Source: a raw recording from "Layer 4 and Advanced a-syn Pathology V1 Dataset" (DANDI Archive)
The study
Alpha-synuclein preformed fibrils, which seed Lewy-like aggregates as found in Parkinson's disease and Lewy body dementia, were injected into mouse primary visual cortex (V1), and neuronal calcium was imaged there in living mice months later. The Thy1-jRGECO1a mice cover the late stage, 11-13 months after injection.

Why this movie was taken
It is one of many recordings, a spontaneous activity run 12 months after injection. The file does not say whether this mouse got fibrils or was a control. Two-photon imaging shows jRGECO1a, a red calcium indicator in excitatory neurons that brightens when they fire; it does not label aggregates. Left: fluorescence, fixed contrast. Right: same field, rise above each pixel's 30th percentile in this clip (dF/F), black 0% to white +30%; fine speckle is noise and embossed edges are tissue motion. The clip is an excerpt (raw frames 231-830 of 3000, 10 Hz), 4 raw frames averaged per movie frame: 150 frames, 0.4 s apart, 0-59.6 s. Frames were rigidly aligned (largest shift 1 px) and smoothed in time and space, so brief events are blurred; bleaching was not corrected. Spatial scale not recorded; the view may be rotated or mirrored.

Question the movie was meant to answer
What spontaneous calcium activity, if any, do labelled V1 neurons show in this minute, where, and is any of it shared across the field?

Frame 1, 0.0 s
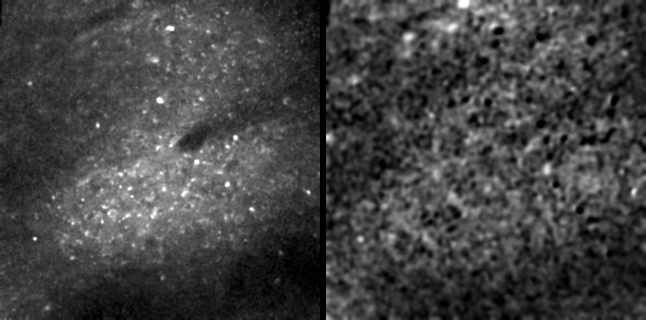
The system is a population of excitatory neurons in the primary visual cortex of a living mouse. When such a neuron fires, calcium enters through voltage-gated channels, binds jRGECO1a and brightens the cell; pumps and buffers then clear it within tenths of a second (half-decay after the last visual response was 110-180 ms in V1 of Thy1-jRGECO1a mice, PMC6181368). With no stimulus programmed, firing would reflect recurrent cortical input, thalamic drive and arousal, so the run tests whether cells fire singly or together. Fibril-seeded alpha-synuclein aggregates could disturb that balance, but this animal's treatment is unknown and aggregates are unlabelled.

The labelled tissue forms a dense band of small bright profiles over diffuse neuropil, bordered by a dark, elongated gap that is probably a blood vessel, since plasma and blood cells carry no indicator. Some profiles are probably somata, a few of them faintly ring-like as expected when indicator is excluded from the nucleus. The brightest compact spots may instead be indicator accumulated in lysosomes, which jRGECO1a is known to do in mouse V1 (PMC4846379), or age-related lipofuscin, so brightness alone does not show firing.

The diffuse neuropil is already raised at this moment, by about 8% on average and more in the labelled tissue than in the sparse lower margin, so axons and dendrites may be sharing input as the clip opens. A compact spot below and beside the vessel and a few near the field's margins stand higher still, making them candidate active cells, but one frame cannot separate a transient from noise or motion.

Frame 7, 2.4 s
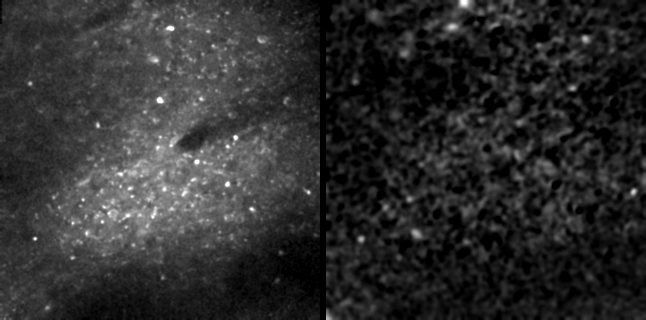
The population's diffuse signal falls by more than half, while individual neurons change independently. Neuropil dF/F stays at 7-8% until about 1.6 s, then drops to about 3% by 2.4 s. Decay over less than a second fits calcium clearing from many axons and dendrites after shared input or arousal-related drive subsides. Over the same 0.8 s the steadily bright compact profiles hold their brightness, so a general loss of light does not explain the fall and a focus shift, which should hit small profiles hardest, is unlikely to be its main cause. The onset preceded the clip.

Against that decline, a soma-sized profile near the upper margin, far from the vessel, brightens from 1.6 s, peaks near 2.0 s about 12% above its surroundings and then dims. Its rise against the falling background suggests a soma firing a short burst. Another compact spot in the lower dense band emerges at 2.0 s and strengthens by 2.4 s. The candidate beside the vessel fades within the first second. The marginal spots persist, so they are weaker evidence for spiking.

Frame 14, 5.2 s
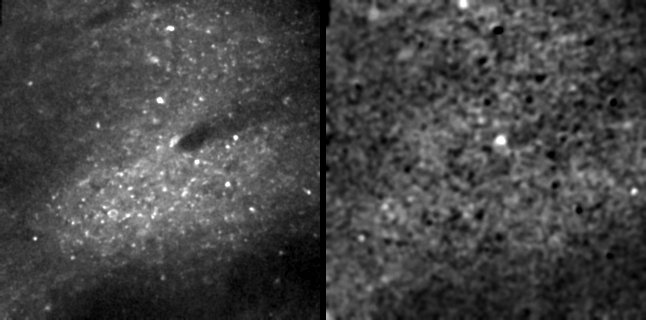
One neuron probably fires a brief burst, after which the diffuse signal recovers across the field. Below the vessel, a compact profile rises sharply by 2.8 s, peaks near 3.2 s about 24% above its surroundings, is still bright at 3.6 s and fades through 4.0 s. Its neighbours do not rise with it, and that isolated time course fits spike-driven calcium entry and clearance in one soma or process. The spot in the lower dense band is already fading at 2.8 s, so these two signals are successive rather than shared.

From 3.2 to 5.2 s neuropil dF/F climbs broadly from about 4% to 8%, as renewed shared input or arousal would produce. Several steadily bright spots look like dark holes in dF/F as this happens, but their own fluorescence stays nearly level while the tissue around them brightens. That is what weakly responsive, perhaps lysosomal, indicator would do amid calcium-loaded neuropil, and it argues against a general brightness change or a large focus shift.

A profile at the vessel's tip brightens gradually from about 3.6 s and is strong by 5.2 s. Sideways tissue shift does not account for it, so it may be a perivascular neuron firing repeatedly, although movement of the vessel wall in depth could also uncover bright tissue there.

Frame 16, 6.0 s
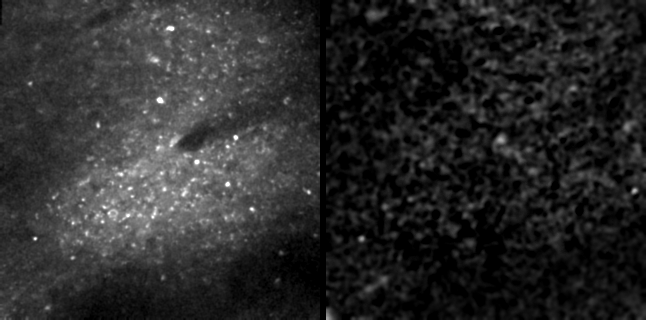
The field-wide rise ends, while the vessel-tip profile fades more slowly than the tissue around it. Neuropil dF/F slips to about 6% by 5.6 s and then to about 2.5% by 6.0 s. Such a fall within tenths of a second is not too fast for this indicator, whose half-decay is 110-180 ms in Thy1-jRGECO1a V1 neurons (PMC6181368), so calcium clearing from many axons and dendrites as shared input subsides can explain it. The steadily bright profiles do not dim measurably with the neuropil, which makes a focus or brightness change unlikely as the main cause. The sparsely labelled zone dims by less, probably through blurred light from labelled tissue above and below it.

The vessel-tip profile stays strongest through 5.6 s and at 6.0 s is still about 14% above its darkened surroundings, roughly two-thirds of its peak. Its slower loss suggests a perivascular neuron with its own activity rather than a simple copy of the population signal, though vessel movement in depth remains possible.

A short, elongated profile in the lower, sparsely labelled margin stands out at 5.2-5.6 s and weakens by 6.0 s, perhaps a weakly active process. No clear isolated soma burst appears.

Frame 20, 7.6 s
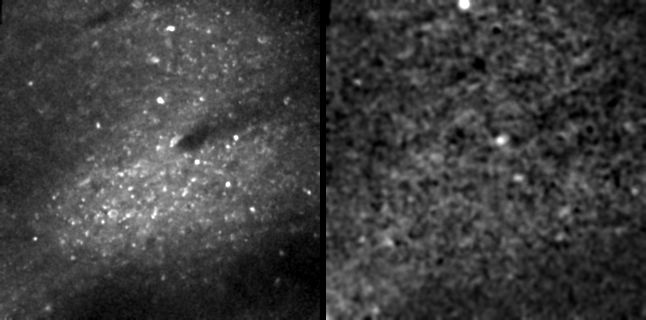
The population falls quiet, then brightens together again. Neuropil dF/F stays at baseline at 6.4 and 6.8 s, begins to recover by 7.2 s, most clearly in the lower dense band and the tissue beside it, and covers nearly the whole field by 7.6 s. A renewed wave of shared input or arousal could load many axons and dendrites with calcium this way. The diffuse fluorescence gains about 10% while the steadily bright profiles gain only about 3%, close to measurement error, so most of the rise is probably calcium in neuropil rather than a change of light or focus. Two such profiles near the upper margin fall below their surroundings in dF/F because the tissue around them rises, as expected of poorly responsive indicator.

The vessel-tip signal, lost by 6.4-6.8 s, returns sharply at 7.6 s. A neuron recruited with the population would do this; sideways motion does not reproduce it, but vessel movement in depth is not excluded.

A compact profile cut by the upper edge climbs strongly from 7.2 to 7.6 s, perhaps a firing neuron, though motion could carry it into view at the border. The elongated lower profile is gone by 6.8 s.

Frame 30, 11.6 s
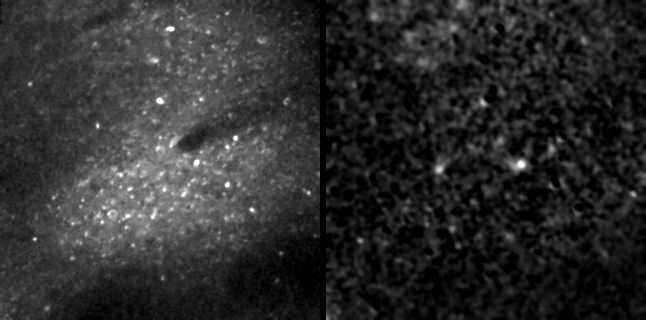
The population's diffuse signal subsides unevenly, then two compact profiles stand out as it declines. Neuropil dF/F dips by 8.4 s, recovers by 9.2-9.6 s, then falls to about 3% over roughly two seconds, with the sparsely labelled lower margin and dense band dropping before the upper tissue. This slower, regional decline fits shared input waning at different times across the tissue. A patch near the upper margin stays raised from 8.8 s, perhaps local neuropil activity.

The vessel-tip profile is strong from 7.6 to 8.8 s while the background falls, fades by 9.6 s as neuropil recovers, and brightens again modestly near 11.2 s. That independence makes a repeatedly firing perivascular neuron plausible, with vessel motion still possible. A profile at the side margin also brightens around 8.0-8.8 s and decays over the next second.

At 11.6 s, a profile below the vessel and a weaker one in the dense band brighten together. Both are probably firing: the dense-band cell lies where sideways motion would change nothing, and at the cell below the vessel, which borders a steadily bright profile, motion explains only a minor part. The paired bright and dark edges at another steady profile above the vessel are motion alone.

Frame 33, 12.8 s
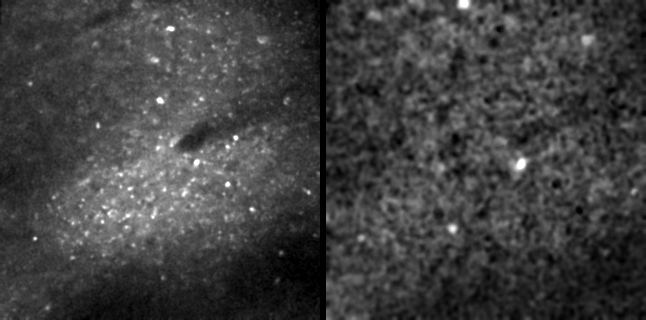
Several neurons probably fire in a staggered sequence before the population's diffuse signal returns. The profile below the vessel is strongest at 12.0-12.4 s and stays high through 12.8 s, while the weaker one in the dense band fades after 12.0 s. They brightened together but decay separately, as expected of two cells rather than one moving tissue. The tissue does shift sideways slightly here, but that accounts for only about a fifth of the signal below the vessel, so sustained firing is the better reading.

A compact profile lower in the dense band climbs to a peak at 12.4 s and holds, while a larger, soma-like one near the upper margin peaks at 12.4 s and then dims.

Neuropil dF/F begins to rise at 12.4 s and is raised nearly everywhere by 12.8 s, more weakly in the sparsely labelled margin. The steadily bright profiles do not brighten with it, so shared input or arousal loading axons and dendrites with calcium explains it better than a change of light or focus. The upper-edge profile surges with it, as at 7.6 s, suggesting a neuron recruited with the population or one moving into view at the border.

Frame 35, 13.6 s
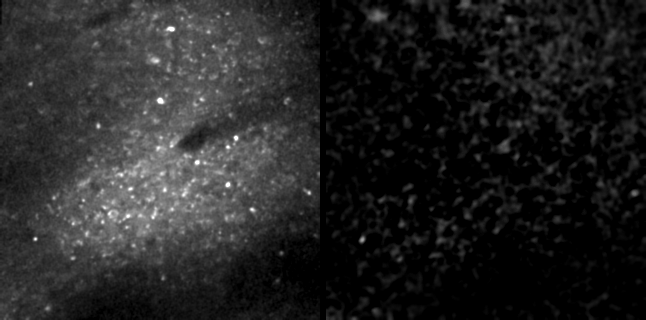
The population's shared signal collapses, and most local signals end just before it. By 13.2 s the profile below the vessel and the soma-like one near the upper margin have lost most of their rise and the one lower in the dense band more than half, while neuropil is still moderately raised. Neurons that stop firing dim as calcium clears, and loss within 0.4-0.8 s is expected for this indicator, whose half-decay is 110-180 ms in Thy1-jRGECO1a V1 neurons (PMC6181368). The tissue also slips sideways by less than a pixel here, which sharpens the end of the signal below the vessel, but the loss remains once that slip is taken out.

The upper-edge profile stays bright at 13.2 s and fades by 13.6 s, so it does not simply follow the other three; a separately active neuron remains possible. Neuropil dF/F falls most steeply over this second step, to near baseline, leaving a weak residue in the tissue beyond the vessel toward the upper margin. The steadily bright profiles do not dim measurably as this happens, so waning shared input is the better explanation and a focus shift can be at most a small part.

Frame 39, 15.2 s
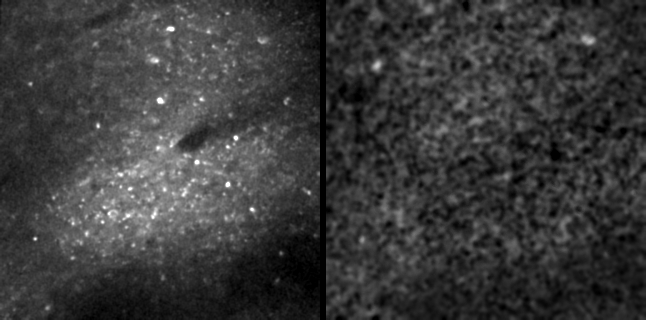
The population stays quiet for about a second, then its diffuse signal returns across the field. Neuropil dF/F is at baseline at 14.0 and 14.4 s, begins to rise by 14.8 s, slightly more in the lower tissue, and is strong nearly everywhere by 15.2 s, now most clearly in the tissue beyond the vessel. Shared input or arousal could load axons and dendrites with calcium in this way. Many small profiles look softer as their surroundings brighten, but their own brightness holds to within measurement error while the neuropil gains about 10%. They lose contrast against brighter neuropil rather than going out of focus, which favours calcium as the source of the rise.

Two compact profiles near the upper corners stand out by 15.2 s. One overlies a soma-sized profile that also brightens in the fluorescence, so it is the better candidate for a neuron recruited with the population; sideways motion explains neither. The upper-edge profile fades during the quiet period. A lower spot persists through it, but it lies on a steadily bright profile, so it is weak evidence for firing.

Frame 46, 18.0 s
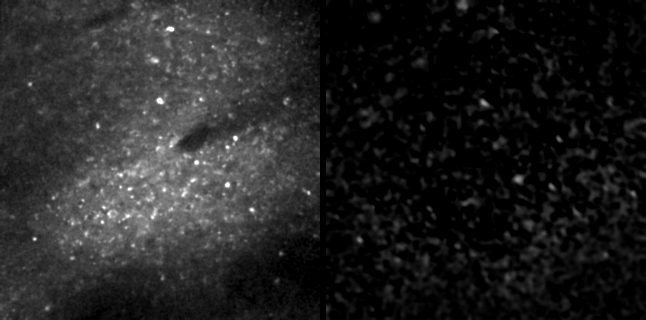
A soma-sized neuron near one upper corner probably fires on its own while the shared signal fades. It brightens through 16.0 s as neuropil dF/F falls around it, then dims by 16.8 s even though neuropil has risen again. This opposite timing argues for its own calcium entry and against simple recruitment by the field-wide signal. The profile near the other corner is strongest at 15.6 s and already fading at 16.0 s.

A short, elongated profile low in the dense band emerges at 16.8 s, peaks at 17.2 s and is gone by 18.0 s, probably a brief calcium event in a process or small soma. The upper-edge profile, raised from 16.0 s, outlasts the others and only weakens at 18.0 s. Below the vessel, the 16.0 s flash borders a steadily bright profile and about a third to a half of it is sideways motion, so it is weaker evidence. Another compact profile there brightens as the neuropil falls at 18.0 s.

Neuropil dF/F dims partly by 17.6 s, then drops to about 1% by 18.0 s, with residue mainly in the lower tissue. Paired bright and dark edges at steady profiles show a small sideways offset, but that offset hardly changes while the signal falls, and the steady profiles do not dim. Waning shared input is therefore the likelier cause.

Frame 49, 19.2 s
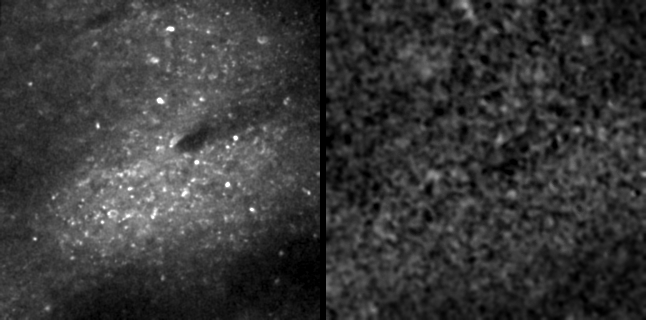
The population stays quiet at 18.4 s, then its diffuse signal returns across the field. Neuropil dF/F begins to rise by 18.8 s and is strong nearly everywhere by 19.2 s, including the sparsely labelled margin. Renewed shared input or arousal could load axons and dendrites with calcium like this. The vessel's edge keeps its sharpness and the steadily bright profiles keep their brightness while the neuropil gains about 7%, so a focus shift is not needed.

Below the vessel, a compact profile persists through the quiet phase, weakens by 18.8 s and is lost as neuropil rises. Its opposite timing suggests a separately active cell, and sideways motion does not account for it; a neighbouring profile appears just as it goes. The spot nearer the upper margin sits on the edge of a steadily bright profile and is motion.

The vessel-tip signal re-emerges with the field-wide rise. Tissue shift in the image plane does not predict it, so a neuron recruited with the population is plausible, with vessel movement in depth still possible. A soma-sized profile near one upper corner and the upper-edge profile also return weakly by 19.2 s.

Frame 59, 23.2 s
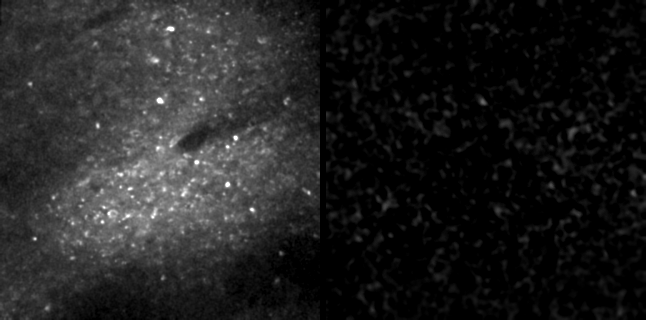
The population's shared signal wanes, returns and then collapses, while candidate neurons brighten in turn. Neuropil dF/F falls from 20.0 s, earliest in the lower tissue, and is low everywhere by 21.2 s. It is raised again across the field by 22.0 s, holds through 22.4 s, and is almost absent by 23.2 s. Renewed input or arousal could load axons and dendrites with calcium and then let it clear; a loss within 0.8 s is within the indicator's reach, and the steadily bright profiles do not dim with it, so a focus or brightness shift is unlikely to dominate.

The upper-edge profile peaks at 22.0 s and has nearly vanished by 22.4 s, just as the soma-sized profile near an upper corner becomes brightest. With neuropil steady, this staggered timing fits two neurons firing separately better than one common movement. A profile near the opposite upper corner is moderately raised around 20.8 s and again at 22.0-22.4 s.

The vessel-tip profile is strongest at 20.0-20.4 s, as neuropil falls. Steady profiles show paired bright and dark edges then, but that sideways shift predicts no brightening at the tip. With its weaker return at 22.0 s, a repeatedly active perivascular neuron is plausible, though vessel movement in depth remains possible.

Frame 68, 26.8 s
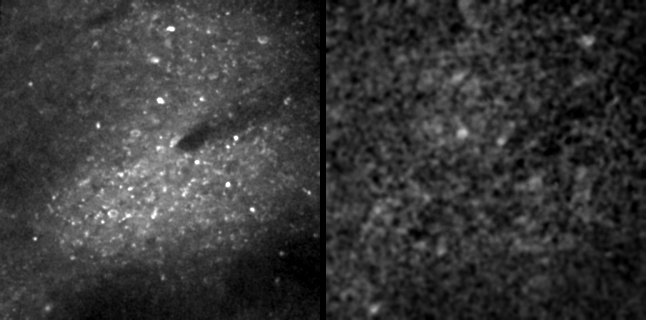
Several neurons brighten together, and one new soma then becomes active, while the diffuse signal follows a different course. Five compact profiles stand out at 24.8 s: at the vessel tip, at the upper edge, near an upper corner, and two in the dense band. Neuropil dF/F, raised since 24.0 s, barely changes, so this may be a brief shared firing event among a few cells; sideways motion explains none of the four away from the edge, but a handful of bursting cells could also coincide by chance. Their decay differs: the dense-band pair is gone by 25.6 s, when the corner soma is still fading, and the vessel-tip profile outlasts the near-complete neuropil collapse at 25.6 s and stays weakly raised as neuropil recovers. That opposite timing makes me favour a perivascular neuron over vessel movement, at least here.

Beyond the vessel tip, a ring-shaped soma appears by 26.4 s and strengthens by 26.8 s, newly distinct in the fluorescence. Indicator in cytoplasm around a dark nucleus fits firing in a neuron. The steadily bright profiles do not change with the concurrent field-wide rise, so recruitment by shared input fits better than a focus shift, which cannot be fully excluded for one cell.

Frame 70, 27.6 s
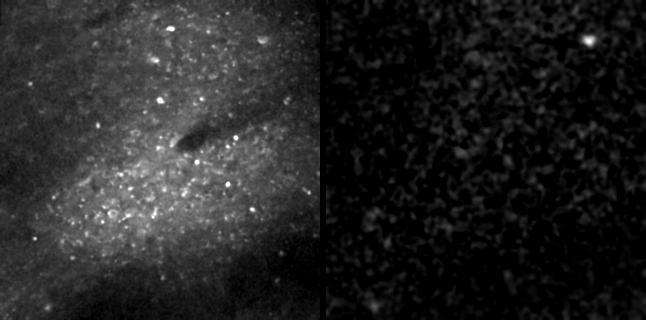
A soma-sized neuron near one upper corner probably fires on its own as the population's shared signal collapses. It is modestly raised at 26.8 and 27.2 s, then brightens sharply by 27.6 s, while neuropil dF/F drops from about 5% to 1%. As at 16.0 s, this opposite timing favours calcium entry in one cell over recruitment by the field-wide signal. Its outline in the fluorescence looks more like a bright crescent, so a change of focal plane through the soma could add to the rise, but sideways motion does not.

The ring-shaped soma beyond the vessel tip has largely faded by 27.2 s, before the steepest neuropil loss, which fits a short burst followed by calcium clearance, though a brief passage through focus would look similar.

At the edge of the dense band, a compact profile stands out only at 27.2 s, too briefly to call firing. The neuropil loss reaches the sparsely labelled margin, but the steadily bright profiles hold their brightness through it, so waning shared input explains it better than a focus shift.

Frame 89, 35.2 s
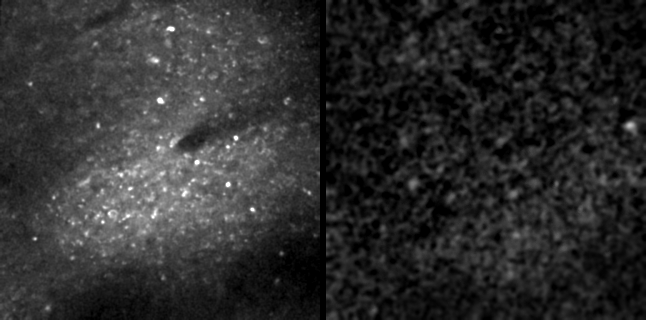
The population's shared signal keeps cycling: it surges, falls silent, rises briefly again and then rebuilds. Neuropil dF/F is raised broadly at 28.8-29.2 s, most in the dense band, is at baseline by 30.4 s, returns to about 2.6% for less than a second at 31.6 s, most in the upper tissue, and is lost again by 32.0 s. It then climbs slowly to about 3% by 35.2 s, mostly in the lower tissue. The steadily bright profiles follow none of these swings, which fits shared input to crowded axons and dendrites.

The soma near an upper corner, brightest at 28.0 s, dims by 28.8 s, disappears, then brightens again at 34.0-34.4 s with the neuropil quiet, which supports repeated, independent firing. A compact profile below the vessel stands out at 28.4-29.2 s and is gone by 30.0 s, probably one neuron's burst. Two dense-band cells and a profile near the opposite upper corner join it at 29.2 s, so this may be limited co-activity.

Near the side margin, another profile appears by 34.0 s and peaks at 34.8 s, probably a separately active neuron, since it is still strong at 35.2 s when the corner soma has faded. One of the dense-band cells also strengthens with the last diffuse rise.

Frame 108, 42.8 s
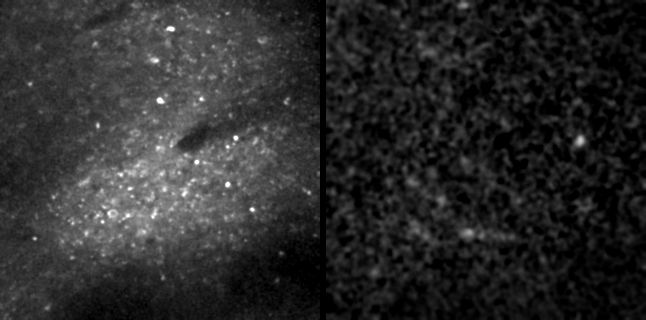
Individual neurons fire in scattered bursts while the population's shared signal rises and collapses several times. Neuropil dF/F peaks near 37.2, 39.6 and 40.8 s, is at baseline near 36.4, 38.4 and 42.0 s, and returns at 42.8 s. During the 40-41 s rise the upper tissue is raised about twice as much as the dense band, and the steadily bright profiles do not follow the swings, so regionally uneven shared input fits better than a focus or brightness shift.

A dense-band neuron gives the clearest event: it flares at 35.6 s, about 22% above its surroundings, stays bright at 36.0 s and is nearly gone by 36.4 s as neuropil falls. Just below the vessel, a compact profile brightens at 36.4-36.8 s, disappears by 37.6 s and returns more strongly to peak at 38.8 s, when neuropil is almost silent. Sideways motion explains little of either event, so this is probably a repeatedly bursting cell. The side-margin profile returns at 38.0-41.2 s, supporting recurrent activity there.

Low in the dense band, a pair of spots appears at 40.0-40.4 s and is lost by 41.6 s. At 42.8 s one brightens again with a thin streak beside it, probably calcium in a process. A separate compact profile at the dense band's margin near the vessel also brightens at 42.4-42.8 s, probably another neuron.

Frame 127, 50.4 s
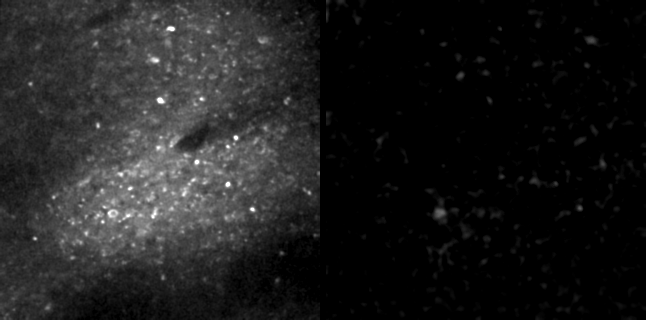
Several neurons fire in succession across the upper tissue, while the population's shared signal rises and falls every one to two seconds. The soma near an upper corner flares at 46.4-47.2 s, in both dF/F and fluorescence, and is largely gone by 48.0 s. By then two profiles toward the opposite upper corner and another between them and the vessel are strong, so these are probably separate bursts rather than one movement. Before them, from 44.0 to 45.6 s, two cells low in the dense band brighten in overlapping turns.

The ring-shaped soma beyond the vessel tip brightens with a modest neuropil rise at 44.8 s, stays bright at 45.2 s as neuropil falls, and brightens again at 48.0 s with the vessel-tip profile. Its recurrence, without sideways motion to explain it, strengthens the case for firing.

Neuropil dF/F peaks near 43.2, 44.8, 46.4, 48.0 and 49.6-50.0 s, with silent intervals at 48.8 and 50.4 s. At 46.4 s the upper tissue gains about 7% and the dense band only 2%, so the input is uneven across the field. Steady profiles hold their brightness through the 48.8 s collapse and the vessel's edge does not sharpen, which favours waning input over a focus shift. A ring-shaped soma in the dense band brightens modestly by itself at 50.4 s, suggesting independent firing.

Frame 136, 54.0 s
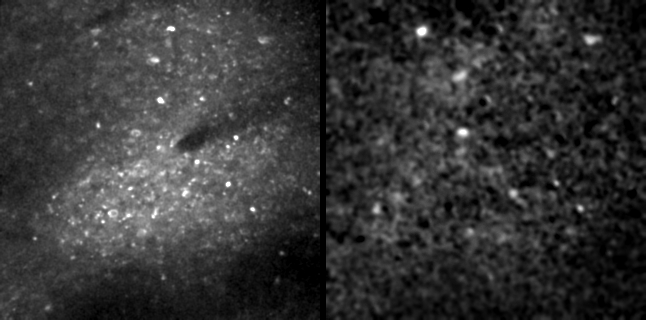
Neighbouring neurons below the vessel probably fire in quick succession, then a more scattered group brightens together. Three compact profiles stand out at 51.2 s while neuropil dF/F is almost at baseline, and a fourth beside them appears by 51.6 s. By 52.0 s that fourth cell is at its brightest, about 25% above its surroundings, and the first three are lost. This staggered timing fits local, sequential firing better than one common movement, although nearby cells could also pass through focus in turn. The dense-band soma from 50.4 s has faded by 51.2 s.

Neuropil dF/F rises by 51.6 s, peaks at 52.0 s, is nearly absent at 52.8 s and returns by 54.0 s. The diffuse fluorescence swings by about 10% each way, whereas the steadily bright profiles change little, so shared input and calcium clearance remain the better explanation.

With the last rise, the ring-shaped soma beyond the vessel tip, profiles near both upper corners and another between them brighten from 53.6 to 54.0 s. Most were also active at 47.6-48.0 s, so they may be a recurring ensemble. Steady profiles do not take up the same brightness pattern at the two times, which gives no support to a return to one focal plane, though small changes in depth cannot be excluded.

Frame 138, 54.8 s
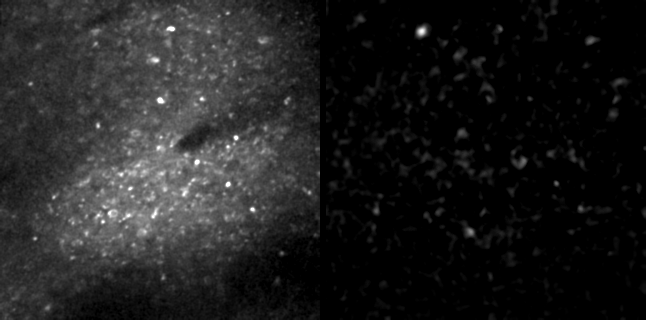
The group that brightened together now breaks apart, and one neuron near an upper corner probably keeps firing as the population's shared signal collapses. Its dF/F stays high through 54.8 s, although the soma near the opposite corner, the ring-shaped soma beyond the vessel tip and the profile between them decline to weak remnants. This separate decay argues against one brightness change driving all four, and with the steady profiles unchanged in the same frames it favours firing over a shared focal plane. Cells at different depths could still leave focus at different times.

Low in the dense band, a soma-sized profile strengthens at 54.4 s against falling neuropil and remains visible at 54.8 s, perhaps firing weakly.

Neuropil dF/F falls moderately by 54.4 s, then almost vanishes, including in the sparsely labelled margin. The underlying fluorescence drops by about 7%, while the steadily bright profiles change by no more than measurement error, so calcium clearance after shared input is the likelier cause. A crescent near the vessel borders a steadily bright profile; sideways movement explains part of it, so it is weak evidence for firing.

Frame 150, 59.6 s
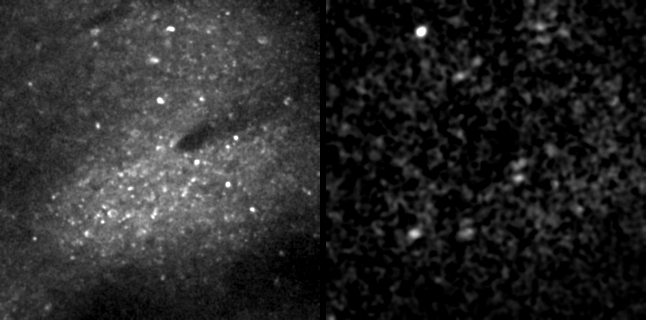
A neuron near one upper corner probably fires in repeated bursts, and other cells join at different times. Its dF/F is lost by 55.6 s, is only modest at 57.2 s when neuropil is near its highest, flares at 58.0 s, nearly vanishes at 58.8 s and is strongest at 59.6 s. This mismatch with neuropil favours its own calcium entry, and sideways motion predicts no change there.

Two neighbours toward the vessel peak in turn at 57.2 and 58.0 s, after the ring-shaped soma brightens near 56.8 s. A cell below the vessel rises briefly at 56.0 s, and a dense-band profile brightens at 57.2-57.6 s. By 59.6 s a pair below the vessel and two profiles low in the dense band are raised, one of them the soma-sized cell from 54.4 s and the other also brighter in the fluorescence.

Over this minute two kinds of activity run side by side: sparse, partly recurring bursts in individual neurons, and a shared neuropil rhythm that returns about every 2.5 s, including the fall at 58.8 s. Steadily bright profiles hold while the neuropil swings, and brightness and neuropil only drift down together, by 7-8% over the minute, as bleaching would do. Shared calcium in axons and dendrites is therefore the best reading of the rhythm, although a small contribution from movement in depth cannot be excluded.

